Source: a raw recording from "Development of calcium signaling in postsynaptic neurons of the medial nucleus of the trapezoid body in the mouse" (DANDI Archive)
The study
The MNTB is an auditory brainstem relay of glycinergic neurons, each driven by a giant glutamatergic synapse, the calyx of Held. The authors image calcium in slices from mice aged one day to three weeks, spanning hearing onset at about day 12, while giving receptor agonists or trains of electrical stimuli.

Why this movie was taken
It is one of many recordings across ages and drugs, not chosen for what it shows. The slice is from a female mouse at postnatal day 7; DHPG, an agonist of group I metabotropic glutamate receptors, is applied, but its time and dose are not stored. Left: widefield GCaMP fluorescence (brighter when calcium rises), not corrected for bleaching. Right: dF/F against the first 40 s, roughly corrected for bleaching, from -5.8% (black) to +17.3% (white); dark grey is no change. Motion is not corrected: paired light and dark edges suggest tissue movement, slow darkening may be bleaching, and bands or uniform shifts may be optical. 100 frames, about 6 s apart, 0 to 594.5 s; every second raw frame, pixels binned 4x4. Scale not recorded; the view may be rotated or mirrored.

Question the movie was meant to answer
Does calcium in MNTB neurons at this age change during a recording with DHPG, and if so when, in which cells and in what pattern?

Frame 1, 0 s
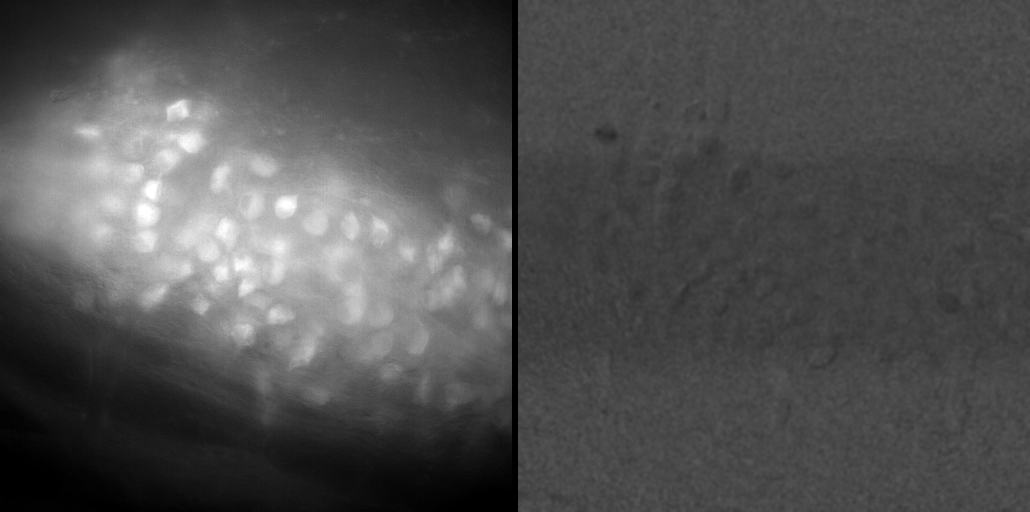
The principal neurons of the MNTB sit at rest here, packed as rounded GCaMP-filled somata in an oblique band of brighter neuropil. By postnatal day 7, other work shows most are contacted by a single calyx of Held, whose glutamate opens AMPA and NMDA receptors and drives spikes that admit calcium through voltage-gated channels. Hearing has not begun; in the animal, the cochlea supplies spontaneous bursts, but a slice has lost that input.

DHPG bypasses the calyx and tests metabotropic signalling directly. Group I receptors (mGluR1 and mGluR5) typically couple through Gq and phospholipase C to IP3, which releases calcium from the endoplasmic reticulum. Membrane currents and store-operated entry can add to or prolong the rise. A response could therefore be a peak, a plateau or repeated oscillations, differing between cells with receptor level and store filling.

No soma stands out as active: dF/F is close to zero across the nucleus, and the broad band crossing cells and background alike is probably optical. A few somata, notably one at the nucleus's edge, are slightly below their own 40 s average, so their calcium may fluctuate soon, though drift could do this. Differences in raw brightness probably reflect GCaMP expression and depth as much as resting calcium.

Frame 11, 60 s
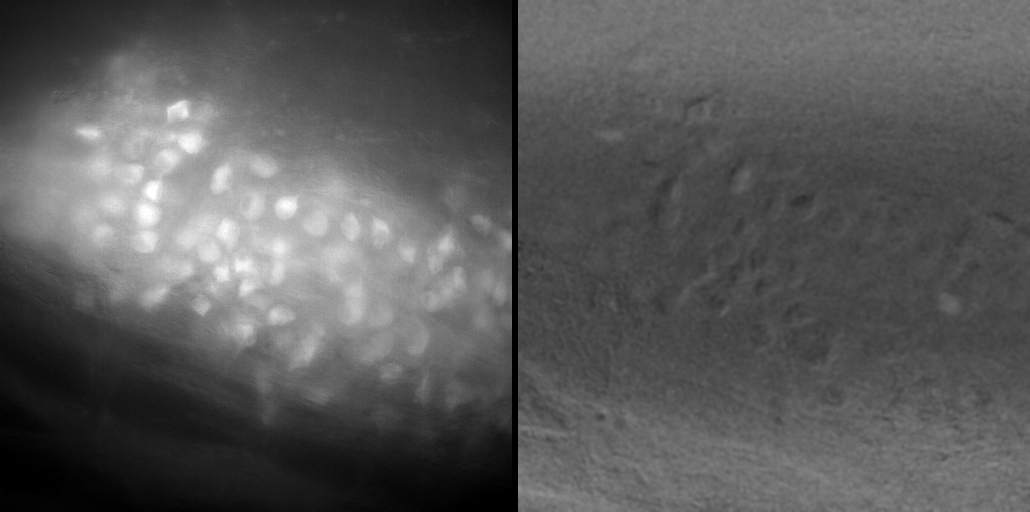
One principal neuron clearly raises its calcium while the rest of the nucleus stays quiet. This soma, deep in the cell band, sits just below its own average until 18 s, steps up between 18 and 30 s, peaks at about 36 s some 3 to 5% above its surroundings, and has lost about a third of that gain by 60 s. It brightens evenly, without a dark edge, so movement explains it poorly.

A small soma at the nucleus's edge also brightens, but gradually from the first frame to 48 s, slipping back slightly by 60 s. Its dim neighbours at the same end creep up with it, so a slow focus change is at least as likely as calcium there.

The deep cell's rise takes 12 to 18 s and decays over tens of seconds, outlasting what one brief spike burst should give. Sustained firing, store release or continued entry could each shape it. With drug timing unknown, spontaneous activity is as plausible as early DHPG; so sparse a response does not look like a population-wide mGluR response.

Most other somata show paired light and dark edges, meaning the slice has shifted. Brightening outside the nucleus is probably optical.

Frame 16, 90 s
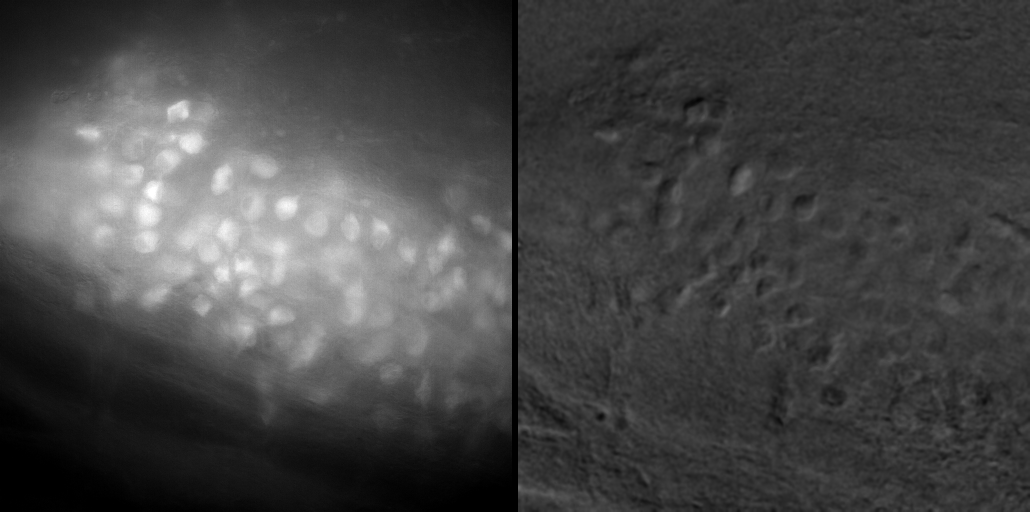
The active principal neuron deep in the cell band is slowly returning toward rest, and no wider response has begun. Its soma loses contrast with its surroundings from 60 s onward and is only slightly brighter than they are by 90 s. Calcium pumps, Na⁺/Ca²⁺ exchange and reuptake into the endoplasmic reticulum normally clear a somatic load within seconds, so a decline this gradual probably means that entry or release is tapering rather than stopping abruptly. Its source remains unresolved.

The small soma at the nucleus's edge still looks raised, but dark borders now flank it, so movement could contribute. The same caution applies to an apparently brighter soma in the upper part of the band.

Between 84 and 90 s the surrounding tissue darkens abruptly along with the nucleus. That is probably optical, not a calcium fall, while sharper cell outlines suggest further slice movement. Neither establishes DHPG arrival; a population-wide rise is still absent.

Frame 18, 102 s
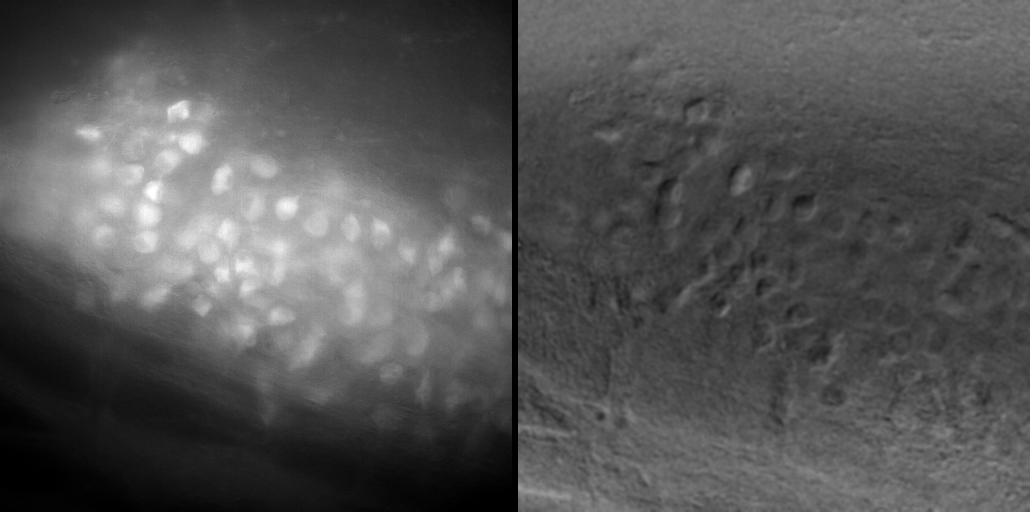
The MNTB still shows no population response: from 90 to 102 s the principal neurons keep nearly the same pattern of calcium, and no additional soma clearly rises. The earlier active neuron deep in the cell band keeps fading and is about 2% above its surroundings by 102 s, consistent with continued calcium clearance, although a dark edge now beside it means slight tissue movement could contribute. The soma in the upper band and the small one at the nucleus's edge look little changed, so a sustained calcium elevation there remains possible but unproven.

Between 96 and 102 s two flat stripes of the picture brighten, one on each side of the middle, while the strip between them does not change. The stripes follow the camera's rows rather than the tissue: where a stripe crosses the nucleus, GCaMP-rich somata brighten by the same 4% or so as the dim tissue beside them. Calcium entry or mGluR-driven store release could not respect such a boundary, so this is probably a fluctuation in illumination or exposure and gives no evidence that DHPG has arrived.

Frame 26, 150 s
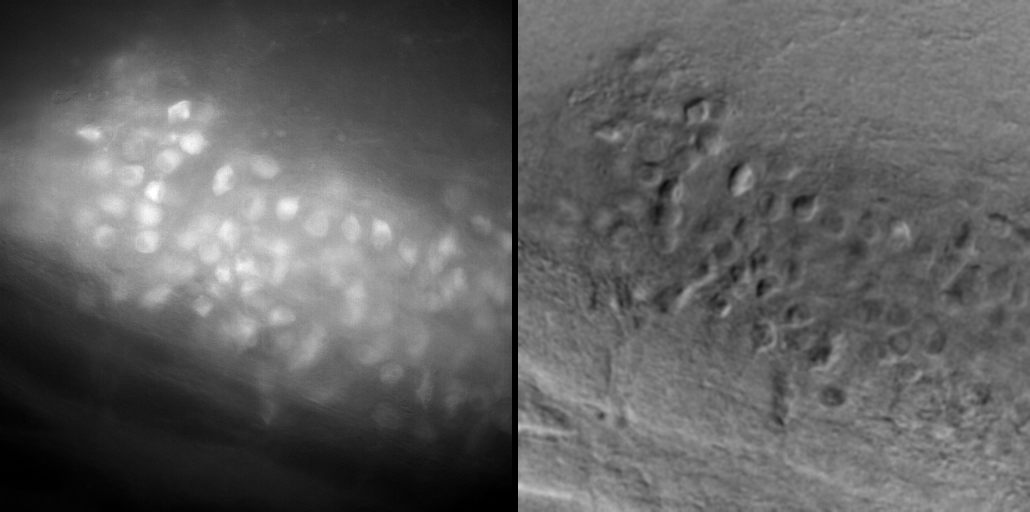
A diffuse brightening spreads through most of the MNTB and the tissue around it late in this interval, but the principal neurons do not stand out from it. Between 138 and 150 s the middle of the nucleus gains about 2% on dF/F, with a similar absolute amount of light added to bright somata and to nearly GCaMP-free tissue. Somata lighting up with calcium would gain most where GCaMP is richest and would rise above their surroundings; the brightness of somata over their surroundings instead continues its slow decline. The extra light is therefore probably optical or carried in by the bathing solution. The slice jolts for one frame at 114 s, and other DHPG recordings in this set show a similar lift between about 130 and 160 s, so it may mark drug solution reaching the slice.

One neuron in the more sparsely packed part of the band ramps up from about 96 s, stands out by 120 s and reaches a plateau some 5% above its surroundings by 138 s. Sustained firing, calcium entry or store release could do this, but the bright crescent on one side and the jolt midway mean a shift in position or focus may contribute. The upper-band soma keeps a bright body and dark flank, which favours displacement over calcium.

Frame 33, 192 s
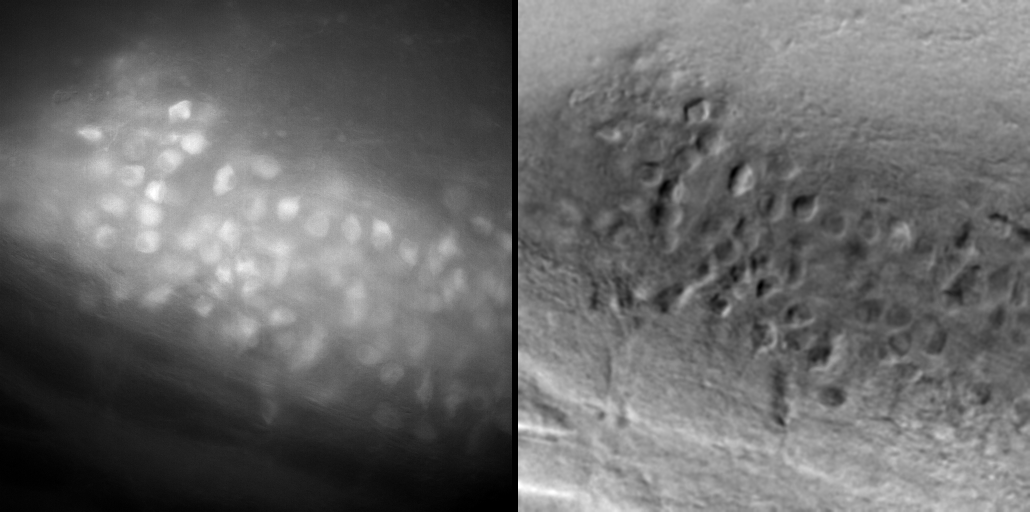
The MNTB principal neurons show no coordinated response from 150 to 192 s, even though the diffuse light over the middle of the nucleus climbs a little further to about 160 s and then holds on dF/F. Few somata rise above their surroundings as it does so; most lose slight contrast, as expected if light is being added over cells and background equally. If that light marks incoming DHPG solution, any somatic calcium rise here is too small to see.

The neuron in the sparser part of the cell band stays about 5% brighter than its neighbours throughout, so any calcium elevation there is being maintained. The small soma at the nucleus's edge fades slightly. The upper-band soma keeps its fixed bright body and dark flank, which still fits displacement better than signalling.

Several somata toward the sparser end look slightly darker than the neuropil around them. Calcium falling below an already low resting level would be hard to detect, so uneven bleaching or a small focus change is more likely.

Between 186 and 192 s the same two stripes brighten as at 102 s, by about 5% in somata and dim tissue alike where they cross the nucleus's upper end. A fluctuation in illumination or exposure probably explains both.

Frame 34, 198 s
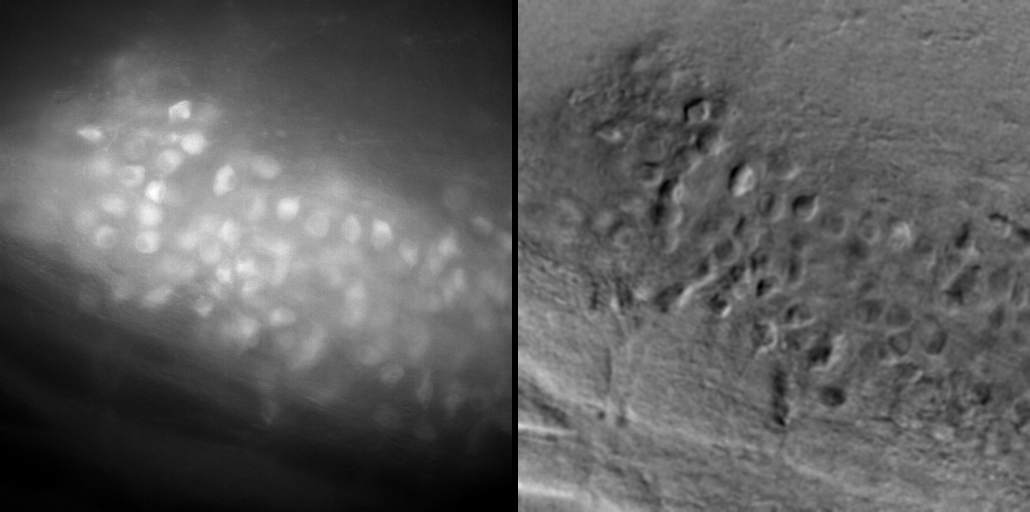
The MNTB principal neurons did not visibly change their calcium between 192 and 198 s. The soma in the sparser part of the cell band remains modestly brighter than its neighbours, and no other soma joins it, so there is still no sign of a shared mGluR response.

The two stripes lose their recent brightening within this one 6 s step, somata and dim tissue inside them falling by the same fraction, while the paired edges around the somata stay fixed. A change that comes and goes by camera row, whatever lies beneath, supports the earlier reading of fluctuating illumination or exposure.

One soma at the nucleus's dim margin is evenly darker than its surroundings, without the bright flank that simple displacement would leave. It has been fading smoothly since about 36 s and by now has lost roughly half of its excess brightness, faster than the nucleus bleaches. A slow leak of GCaMP or a gradual drop out of focus would do this; a neuron relaxing from high calcium is possible but would be unusually slow.

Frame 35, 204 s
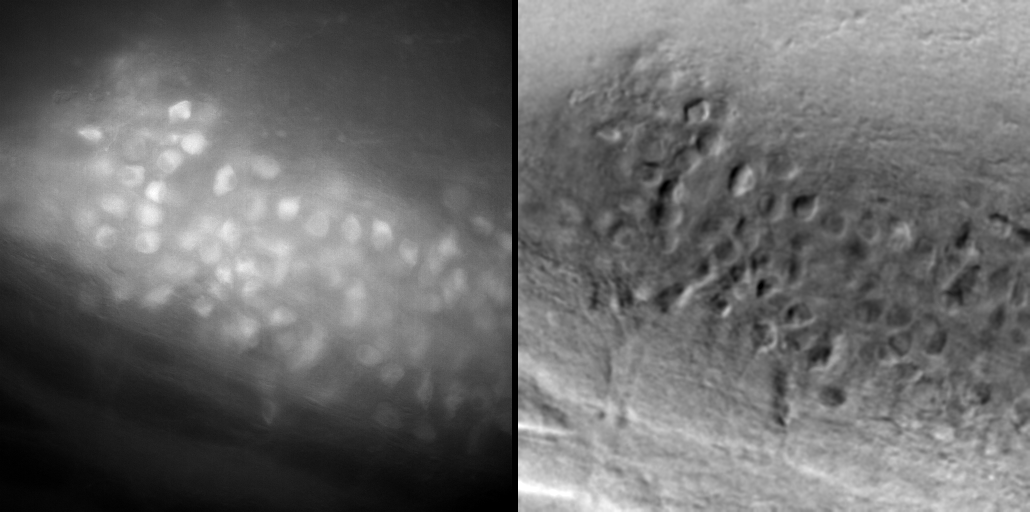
The MNTB principal neurons hold the same calcium pattern from 198 to 204 s. The soma in the sparser part of the cell band stays modestly brighter than its neighbours, the one at the dim margin stays evenly darker, and no other soma rises, so DHPG-driven store release or calcium entry is still not evident.

The two stripes brighten again, after dimming one frame earlier. Immature astrocytes elsewhere express mGluR5 and make strong calcium signals through it (PMC8952801), so a glial response is worth considering. Glial calcium, however, should appear as separate cells or a spreading wave. This change has flat borders, spares dim tissue lying level with the middle of the nucleus, and lifts principal neurons at the nucleus's upper end by the same 6% as the weakly fluorescent tissue next to them. Fluctuating illumination or exposure fits that; glial signalling does not. The middle of the cell band looks darker mainly by comparison, so this is not evidence that neuronal calcium fell.

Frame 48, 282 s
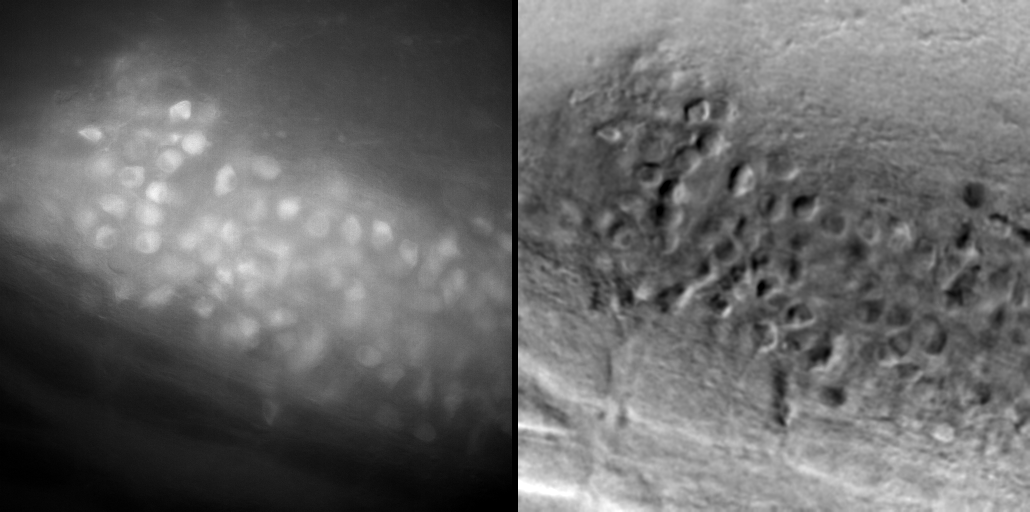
One neuron at the margin of the sparser end loses most of its fluorescence while the rest of the MNTB stays near rest. Its soma is a round, crisp-edged disc in raw fluorescence until about 240 s; the excess light over its surroundings then falls by about half near 265 s and by roughly three quarters by 282 s, leaving a distinct dark disc on dF/F. The whole soma fades without a bright flank, its outline does not blur or spread as it goes, and its neighbours do not follow, so slice movement, defocus or ordinary bleaching explain it poorly.

The likeliest cause is that its membrane failed and GCaMP leaked out over some 40 s. Alternatively, this neuron held high calcium from the start and cleared it when tonic firing or calcium entry stopped, but GCaMP keeps some fluorescence at rest, and little is left here. Recovery would favour a calcium change; permanent loss would favour leakage.

The small edge soma remains brighter than its surroundings, but several neighbours at that end brighten slowly too, so sustained calcium there is unproven. DHPG-driven store release should raise calcium, so none of this shows a population mGluR response.

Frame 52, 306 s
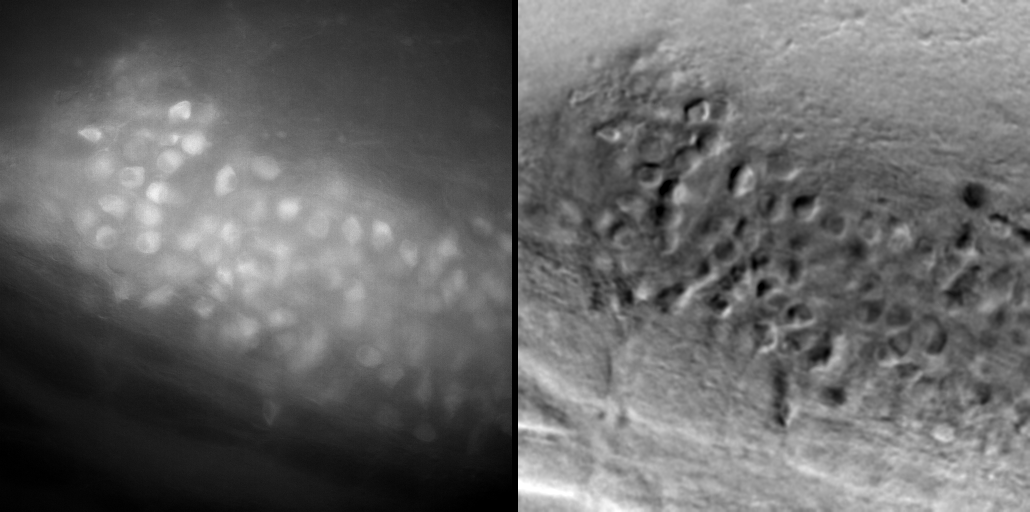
The MNTB principal neurons stay near rest from 282 to 306 s, with no soma newly raising its calcium and no shared response to DHPG. The neuron at the sparse-end margin that lost its fluorescence has not recovered; its soma remains a solid dark disc and, if anything, deepens slightly. Persistent loss leans a little toward membrane failure and GCaMP leakage, but a neuron that has simply stopped sustained calcium entry could also stay dim this long.

At 300 s the slice shifts briefly: dark and light edges swing to a new side of many somata together, then return by 306 s. Calcium would not rise and fall on opposite sides of so many cells at once. The upper-band soma's dark flank swings with them, which supports the earlier displacement reading. By contrast, the dimmed neuron stays dark across its whole body and the small edge soma stays bright, so their fluorescence changes are less easily explained by sideways movement.

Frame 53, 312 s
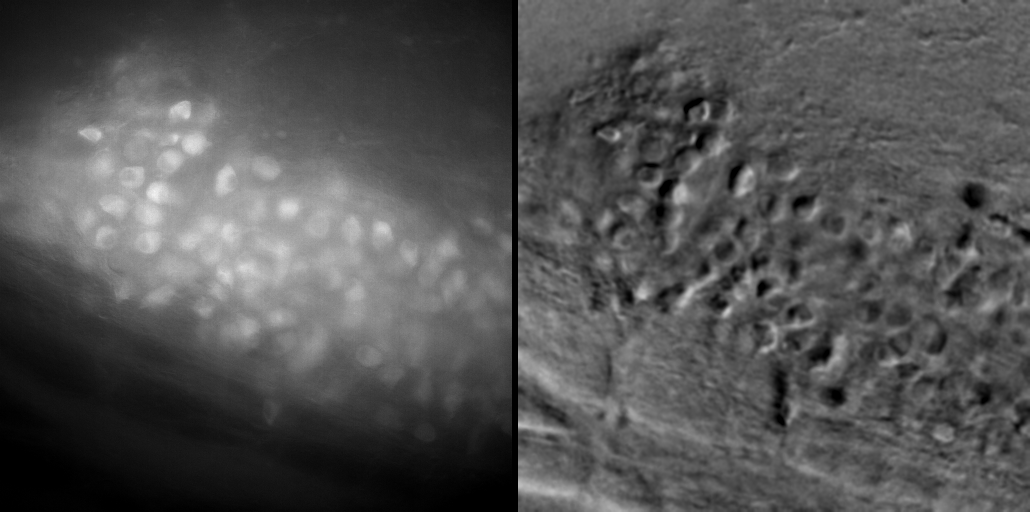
The MNTB principal neurons keep the same calcium pattern from 306 to 312 s. Almost every soma holds its brightness relative to its surroundings, so a shared response to DHPG is still absent halfway through the recording. The neuron at the sparse-end margin remains a solid dark disc. With no recovery after roughly 40 s, GCaMP leakage and a lasting end to calcium entry both remain possible, leakage more so. The small edge soma stays brighter than its surroundings.

Light falls across the whole field within 6 s: by about 7% in the upper stripe, in somata and dim tissue alike, somewhat less in the lower one, and by only 1 to 2% in the middle of the nucleus. Neurons, glia or axons clearing calcium should fade as separate cells or processes, and nothing of that kind appears. This is mostly the earlier row-wise flicker in illumination or exposure. Because cell contrast survives the change, it neither hides a neuronal response nor reports one ending.

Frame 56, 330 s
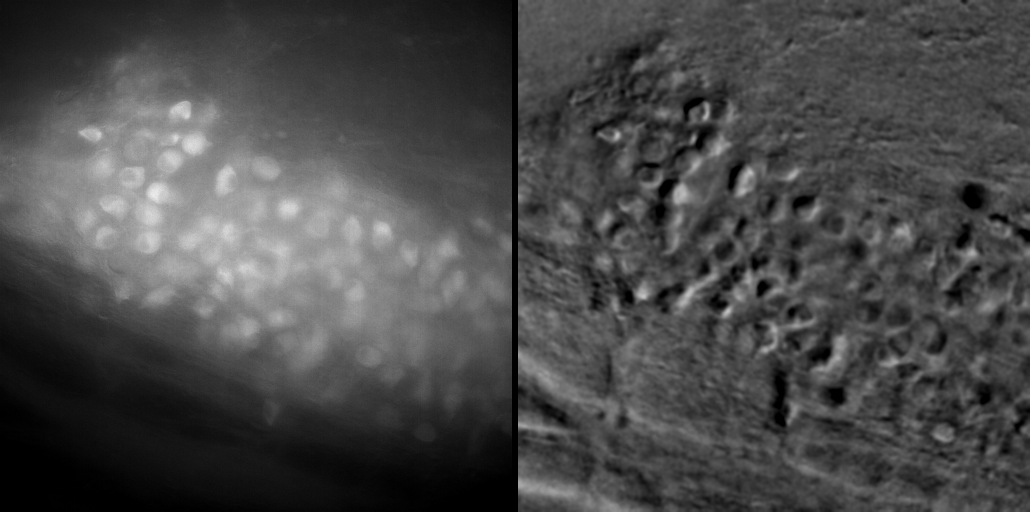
The MNTB principal neurons show no visible calcium change from 312 to 330 s, although the diffuse light laid over the nucleus since about 140 s is now draining away. The middle of the nucleus and the dim tissue level with it lose similar fractions, 3 to 4%, in 18 s. Somata cooling from a calcium plateau would lose contrast with their surroundings; they keep it. If the added light came with the drug solution, its loss would mean washout has begun, and DHPG would have been present from roughly 140 to 310 s without a visible somatic response. That timing is a guess, because the drug times are not stored.

Group I mGluR responses in other neurons often last many seconds or repeat over tens of seconds, so a strong one should show at this sampling rate. A weak one could escape widefield GCaMP.

The neuron at the sparse-end margin stays dark across its whole body about a minute after its loss became distinct, so leakage of GCaMP becomes slightly more likely. The two stripes brighten at 324 s and dim again by 330 s, somata and background together, which again fits flickering illumination or exposure.

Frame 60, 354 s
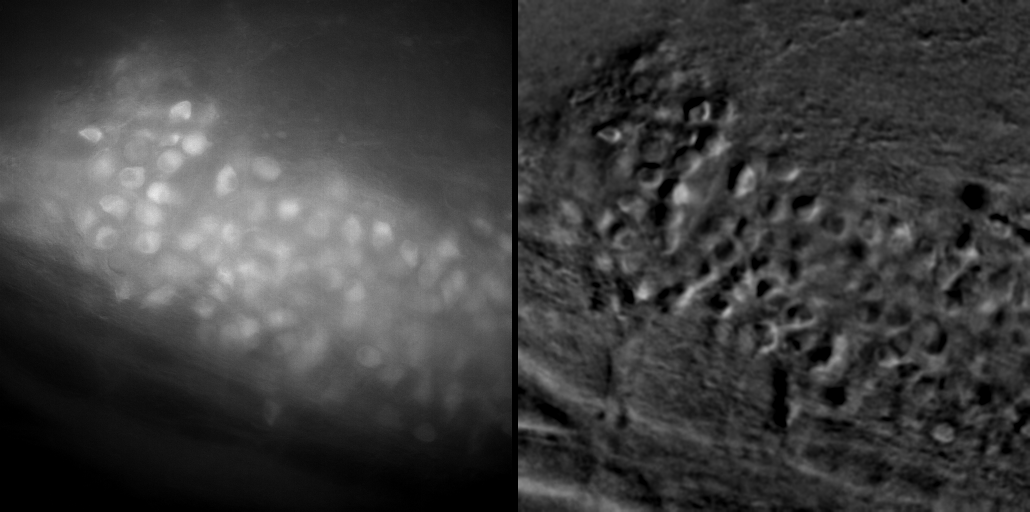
The MNTB principal neurons hold the same calcium pattern from 330 to 354 s: no soma begins a peak, plateau or oscillation, and each keeps its brightness relative to its neighbours. DHPG-driven store release or calcium entry therefore remains undetected nearly six minutes into the recording.

The neuron at the sparse-end margin stays uniformly dark, now more than 80 s after its loss became distinct. Each interval without recovery makes GCaMP leakage a little more likely, but cannot exclude a neuron that has settled at low calcium. The small edge soma is still brighter than its surroundings; that end of the nucleus is also coming into sharper focus, so sustained calcium is not the only reading.

The whole field darkens by about 3 to 4%, nucleus and weakly fluorescent tissue by similar fractions, while the cells keep their contrast and edges. Bleaching and the end of the earlier diffuse light explain this better than calcium clearance, which would not take the same share from tissue with almost no GCaMP.

